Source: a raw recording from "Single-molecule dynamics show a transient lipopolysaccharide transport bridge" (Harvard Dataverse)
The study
The authors follow single dye-labelled subunits (LptA, B, C, D or E) of the machine that carries lipopolysaccharide (LPS) from the inner to the outer membrane, in bacteria inferred to be live Escherichia coli. Some recordings are for tracking, slower ones for spot lifetimes; conditions include induced Lpt proteins and LpxC inhibition, with controls.

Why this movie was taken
It is one of several recordings of labelled LptB in cells carrying an arabinose-inducible LptC-LptA fusion, here induced (concentration unknown); others are uninduced controls. Grey: LptB, the cytoplasmic ATPase of the inner-membrane complex (label identity inferred from strain numbers; tag and dye unknown). TIRF lights only the cell side next to the coverslip; cell outlines are not shown. Single panel, first 150 of 400 frames, 0.50 s apart, 0 to 74.8 s; no stimulus during filming. A spot-rich 30.7 µm square, 0.080 µm per pixel, lightly smoothed, static background subtracted, fixed contrast (brightest objects saturate), no bleach or drift correction. Spots can vanish by bleaching, blinking or leaving the lit zone; some may be dye on the glass. Brightness and spot counts cannot be compared between movies.

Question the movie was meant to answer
How do labelled LptB spots behave over time, including how long they last, when the LptC-LptA fusion is induced?

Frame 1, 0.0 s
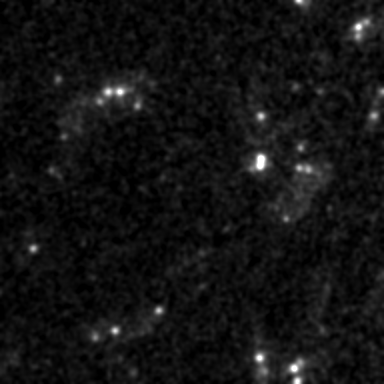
LptB is the motor of the lipopolysaccharide export machine. In E. coli, as known from other work, two LptB ATPases sit on the cytoplasmic face of LptF and LptG, and their ATP cycles pull LPS out of the inner membrane and push it through LptC and a periplasmic LptA bridge to LptD and LptE in the outer membrane (PMC9972910). An LptB in a complex joined to that bridge should be held nearly still by the outer membrane, whereas an unbridged complex should drift in the fluid inner membrane; another inner-membrane protein, TolA, does slow to outer-membrane mobility when a colicin links it across the envelope (PMC5852019). The induced LptC-LptA fusion may alter how often or how long complexes stay bridged, and spot motion and lifetime are the readouts.

At the start, about twenty clear LptB spots and a dozen fainter ones appear, many along elongated hazes that probably mark cell bodies. The curved haze, with a close pair of spots along it, the broad one and the lower-left one look too large for single cells, so each is probably a small group of adjoining cells. The spots' sharpness fits slow or anchored molecules; faster LptB would blur and may contribute to the haze, as would autofluorescence. One saturated object near the broad haze is two overlapping foci about 0.5 µm apart, so it contains several dyes, as a cluster or debris. Isolated spots without haze could be dye on the glass. One frame cannot yet separate bridged from mobile LptB.

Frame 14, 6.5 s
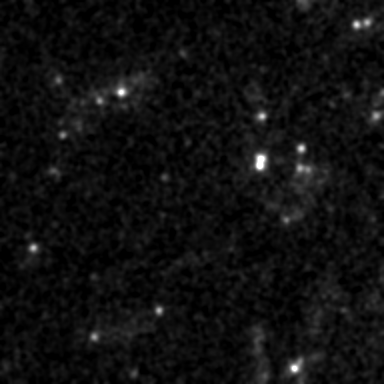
Most of the labelled LptB that can be followed stays put, as expected if those complexes are held by a bridge to the outer membrane. The adjacent pair at the upper end of the broad cell group and the two outer spots on the lower-left group shift by about 0.1 µm or less in 6.5 s. Even slow membrane diffusion, around 0.01 µm²/s, would carry a free complex roughly half a micrometre, and a simple one-helix inner-membrane protein moves at about 0.4 µm²/s in E. coli (PMC4276291). Stillness is not proof of bridging, though: an isolated spot without haze is just as fixed and may be dye on the glass.

Other LptB spots end abruptly and at different times: one of the close pair on the curved group by 1.0 s, the middle spot on the lower-left group between 2.0 and 3.0 s, and a bright one near the lower edge between 4.5 and 5.5 s. None visibly drifts off first. Single-dye bleaching or blinking is probable, but bridge release followed by fast, blurred diffusion would look similar. The haze over the broad group fluctuates from moment to moment without a lasting fall, as a blurred pool of mobile LptB might, though noise and autofluorescence also contribute.

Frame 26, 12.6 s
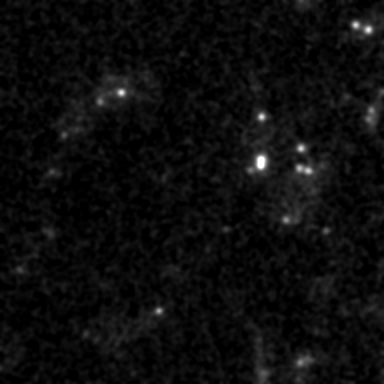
LptB now shows two behaviours at once: most followed molecules stay anchored, while others move. On the lower-left group, one outer LptB that had been still creeps about 0.75 µm between 6.5 and 9.5 s, then is lost by 11.5 s, while its partner at the other end stays put. It can be followed at every step on the way, so this is probably one molecule: a complex freed from its outer-membrane bridge and drifting in the inner membrane, or dragged with a still-attached anchor. Its early stillness was temporary either way.

In the close pair at the upper right, one spot holds its place while its companion is lost, a signal appears nearly 2 µm away from 7.5 to 9.5 s, and another shows near the first site from 12.0 s. Fast hops or different molecules taking turns would look alike there. On the far left, by contrast, two LptB spots roughly 2 µm apart are present together at 8.5 and 10.5 s, so they are different molecules; the brighter also wanders about 0.5 µm.

The bright LptB at the lower edge ends between 9.5 and 10.5 s without drifting, which suggests bleaching. The broad group's adjacent pair and the curved group's brightest LptB remain fixed.

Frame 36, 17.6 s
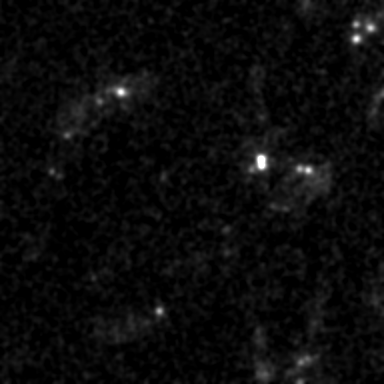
LptB losses continue without visible escape. The LptB just above the pair on the broad group stays in place, dims by 15.1 s and is gone at 16.1 s, while the bright one at the end of the vertical thin cell, above the saturated object, ends between 16.6 and 17.6 s. Bleaching fits both, though release into blurred diffusion does not have to leave a track.

The LptB at the broad group's lower end also ends between 16.6 and 17.6 s after more than 16 s at one site. The haze around it flickers, but averaged over several seconds the cells keep their outline, so cell movement does not explain the loss; bleaching, blinking or release remain. The adjacent pair still holds.

Three LptB spots coexist at the upper right by 17.6 s, which favours different molecules taking turns over one hopping far. On the curved group, a new LptB appears by 13.6 s and is lost by 16.1 s, while its bright neighbour stays fixed. The lower part of the saturated object moves about 0.2 µm from the upper one, so the two separate cleanly around 14 to 17 s and can shift independently.

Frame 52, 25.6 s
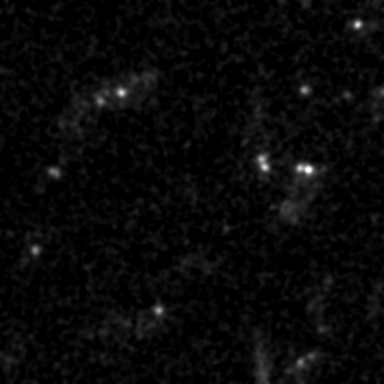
LptB signal now grows as well as disappears. The steadier member of the broad group's pair becomes roughly twice as bright from about 22 s and stays so, without moving more than 0.1 µm. A second labelled LptB joining the same place, or a dark dye on it recovering, would explain that step. The opposite happens at the saturated object, whose upper part falls sharply at about 24 s while the lower stays bright, as expected when one or a few of several dyes bleach or blink.

The cells beneath the pair hold their position when the fluctuating haze is averaged, so the pair and the envelope have been still together. That is compatible with bridged LptB, but cannot exclude dye on the glass, because nothing has moved that would tell them apart.

Brief LptB signals appear beside the curved group's bright spot around 19.1 s and near the broad group's lower end from about 20.6 to 22 s. Short binding, blinking or rapid bleaching could each explain this. At the upper right, one LptB ends after 20.1 s and another fades and returns at nearly the same site, favouring blinking over hopping, though rebinding is possible. The lower-left LptB and the curved group's brightest one remain fixed.

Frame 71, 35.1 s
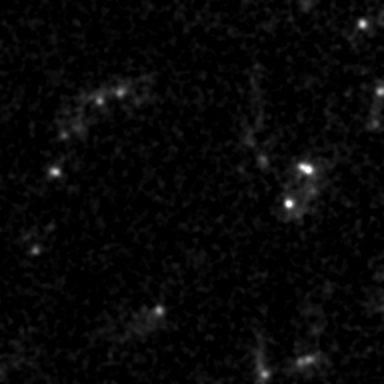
LptB changes sharply at several separate sites while the cells themselves stay in place. Both parts of the two-part object, at the tip of a thin hazy cell, fall to a faint remnant: the upper one fades into its neighbour at about 29 s, and the lower follows within a second after shifting about 0.4 µm toward it. The thin cell's haze does not pivot, so blinking, bleaching or release of several dyes fits better than the whole tip lifting, although the near coincidence is unusual.

At the broad group's lower end, a weak LptB signal is present by 28.6 s and climbs over about two seconds, from 33 to 35.1 s, to saturation at one site. That gradual rise, with no matching change in the haze, suggests several LptB gathering or several dyes recovering, rather than one dye switching on.

In the adjacent pair, one LptB closes in on its still-fixed partner by about 0.3 µm between 30.1 and 32.1 s, so dye on glass now fits that molecule poorly, unless another LptB replaced it.

The curved group's brightest LptB falls to about half at 27.6 s, just as the isolated spot below it roughly triples. A lower LptB on that group returns at 29 to 30 s to the place it occupied before 18.5 s. At the upper right one LptB is lost by 30.6 s while its bright neighbour jumps about 0.3 µm and then holds. The lower-left LptB remains fixed.

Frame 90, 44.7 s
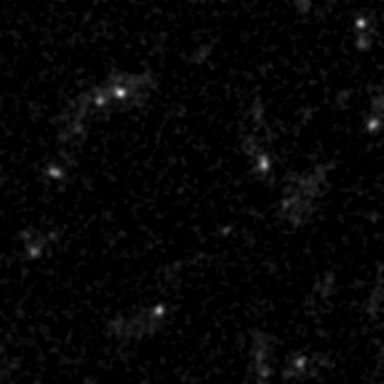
Labelled LptB leaves the broad group one molecule or group at a time, while the cells stay against the glass. Its pair loses the steadier, doubly bright member by 38.2 s and its mobile member between 41.7 and 43.2 s, and the lower-end LptB weakens after 42 s to a trace at 44.7 s. The haze persists and keeps its outline, so cell lift-off explains this poorly. Staggered bleaching or blinking is probable, with release into fast diffusion still possible.

Before its loss, the mobile LptB steps back from its fixed partner by about 0.35 µm at 35.1 to 36.6 s, then holds for 5 s. The lower-end LptB shifts about 0.4 µm by 38.2 s and part of the way back by 39.7 s. Such step-and-hold motion in cells that do not move suggests local slippage or switching between anchored states, though molecules could be replaced or two close ones could change in brightness.

The thin cell's tip brightens again by 44.7 s, at the lower of its two sites only; the faint upper one barely changes. Bleaching alone cannot explain that recovery, and a change at one site but not at its neighbour favours blinking or an arriving LptB over tilting. The curved group's brightest LptB also jumps back up at about 38 s. That spot, its neighbour and the lower-left one stay fixed.

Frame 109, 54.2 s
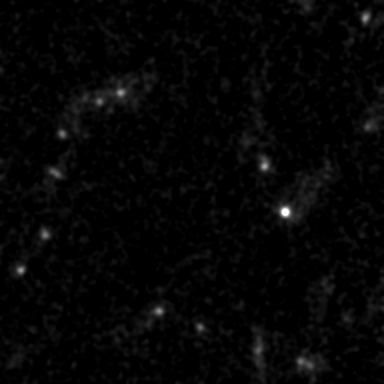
LptB reappears where it had been lost, so loss of signal at a site has not meant permanent bleaching there. The broad group's lower-end LptB recovers from 45 s, jumps to saturation between 47.7 and 49.2 s, and holds to 54.2 s after shifting about 0.2 µm. The haze shows no matching jump, so dyes unblinking or several LptB arriving are better explanations than the cell end tilting. On the neighbouring thin cell, the lower tip site saturates from 47.7 to 51.2 s and falls again while the faint site 0.5 µm above it stays almost constant, which also speaks for blinking or exchange of LptB and against tilt.

On the far left, LptB appears about 1.8 µm from its earlier site by 47.7 s and stays to 54.2 s. A second holds farther up, so at least two molecules are present. A very bright upper-right LptB lasts about 3 s, from 48.7 to 51.7 s, without visible drift, and the LptB nearest the corner creeps about 0.5 µm between 51.2 and 54.2 s.

The curved group's brightest LptB alternates between high and low while its fixed neighbour stays at one level, so dark states of that site's own dyes fit better than a lift of the cell. Another LptB is back near the group's lower end by 51.2 s, close to the site that went dark at about 44 s.

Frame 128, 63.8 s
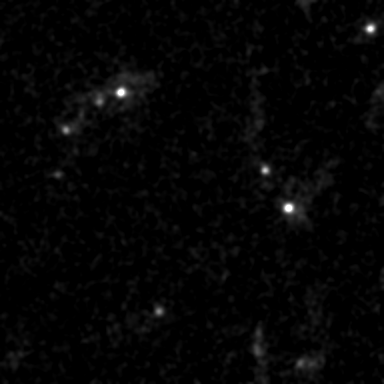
Some LptB sites hold molecules that go dark independently of their surroundings. The curved group's brightest LptB recovers to saturation by 55.7 s, weakens by 59.2 s and saturates again by 60.7 s, while its neighbour barely changes: blinking, or exchange of LptB at one site, fits. Another LptB beside it is present from about 60.2 to 63.3 s but gone by 63.8 s.

The thin cell's tip loses one part of its elongated LptB signal between 57.2 and 59.2 s, while the other holds to 63.8 s. Separate molecules are likely, with bleaching or release of one, not tip lift.

On the far left, one LptB creeps about 0.65 µm along the cell toward a steadier neighbour before vanishing by 60.7 s. That neighbour, fixed since about 46 s, then shifts about 0.3 µm and is lost at about 63 s. A loosened anchor followed by loss would look like this, though movement of that thin cell cannot be excluded. The broad group's lower-end LptB jumps about 0.4 µm, mostly between 60.2 and 60.7 s. The averaged haze does not shift with it, so the focus seems to move within its cell, or its brightness passes to a second molecule close by. The lower-left LptB remains fixed.

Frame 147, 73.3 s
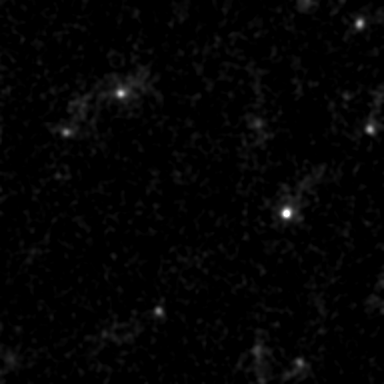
LptB molecules keep ending at fixed sites after long dwells, so bleaching and release still cannot be told apart. At the thin cell's tip, the remaining LptB holds still until 70.3 s and is gone by 71.8 s. A fainter LptB about 4 µm away, at the near end of the separate vertical cell, was already visible from about 67 s, so it is not the same molecule having moved. The curved group's long-held neighbour is lost in one step between 71.8 and 73.3 s after keeping a constant level since the start, as expected of a single dye. The group's lower-end LptB fades and recovers nearly in place, favouring blinking.

The upper-right LptB is replaced between 65.3 and 66.8 s by one about 1 µm away, which then holds to 73.3 s. A hop followed by recapture or a different molecule could explain that. At the right edge, an LptB at the lower end of a narrow cell flickers at one site from about 68 s, dark at 70.8 s and bright again by 73.3 s.

The broad group's lower-end LptB moves back about 0.4 µm, mostly by 66.8 s, to within 0.2 to 0.3 µm of where it sat before its jump. The cells' averaged outline stays put, so the focus is probably switching between two neighbouring resting places. The lower-left LptB has now lasted 73 s and moved less than 0.05 µm, through stable anchoring or as dye on glass.

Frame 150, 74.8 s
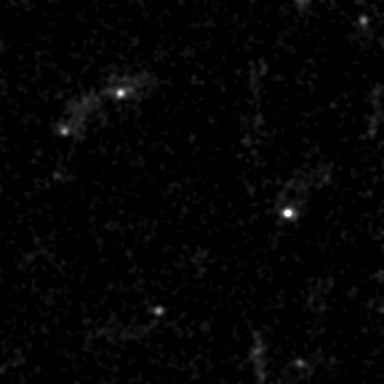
One more stationary LptB goes dark while its cell stays against the glass. The LptB at the lower end of the narrow cell at the right edge drops sharply within 0.5 s, by 73.8 s, leaving only a trace near the same site while the cell's haze remains. It had already been dark at 70.8 s and come back, so blinking is the best reading here, though bleaching, or release into fast, blurred diffusion, would look the same over so short a time.

The upper-right LptB, which had been holding position, creeps about 0.4 µm in 1.5 s and dims. Slow drift after its anchor loosened is possible, but with no clear outline there, cell movement cannot be excluded. The curved group's lower-end LptB and the broad group's lower-end LptB shift only 0.1 to 0.2 µm, and the lower-left one remains fixed.

Over the movie, LptB dwells range from about a second to over 70 s. Whether the induced LptC-LptA fusion lengthens them needs the uninduced controls and a bleaching correction.

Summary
LptB is the ATPase that drives LPS out of the inner membrane. As known from other work, complexes joined to the outer membrane by a periplasmic LptA bridge should be nearly still, while unbridged ones drift. Here, most trackable LptB stayed put from 0 s, with a minority moving: one crept about 0.75 µm along the lower-left cell group between 6.5 and 9.5 s, and one of the broad group's pair stepped between resting positions from 30.1 to 36.6 s. Dwells ranged from about a second to the whole 74.8 s. Many ended abruptly in place, probably by bleaching or blinking, and clear LptB spots fell from about twenty at 0 s to about six. Some sites went dark and lit again, or rose in steps: the broad group's steadier pair member doubled at about 22 s, and the lower ends of the broad group and thin cell dimmed and recovered. The cells kept their outlines when the haze was averaged, and neighbouring spots did not change together, so blinking, exchange and multiple dyes explain this better than cell tilt.

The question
Partly. In these induced cells, LptB is mostly stationary, with occasional slides or steps and a broad lifetime range. The lower-left LptB and the curved group's brightest site are occupied throughout and move 0.05 µm or less, whereas the broad group's upper pair is lost at about 38 and 42 s; the 6.5–9.5 s slide shows that stillness can end. Lifetimes remain ambiguous: abrupt losses could be bleaching or release, the longest dwells could be dye on glass or successive molecules, and fast LptB would blur away. Stillness alone does not report the fusion: most spots followed in two uninduced recordings also move less than 0.15 µm in 5 s (81 and 87%, against 67% here and 79% in another induced one). These are single crops, so whether the fusion changes binding needs lifetimes pooled over many cells with a bleaching correction.

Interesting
1. LptB signal recurs at the same places on the curved group: its brightest site switches repeatedly between high and low without moving, and a lower site goes dark and returns twice. These could be preferred bridge sites where complexes exchange, but blinking is at least as likely. Confidence is low; two-colour LptB labelling and blinking measured on fixed cells would test it.

2. A bright LptB focus at the broad group's lower end brightens gradually over about 2 s to 35.1 s, fades near 44.7 s, returns by 49 s, and shifts by up to about 0.8 µm in steps while the cells' averaged outline stays in place. Several complexes may gather and switch between nearby sites, or close neighbours may blink in turn. I am moderately sure the cells do not carry it, but unsure it is a cluster; a membrane stain and bleaching-step counts would help.

3. LptB can be still, move, then be still again (30.1–43.2 s). A complex may lose and regain its bridge, or be replaced. Confidence is low to moderate; faster tracking with outlines, and LptA depletion, should show whether pauses need bridging.

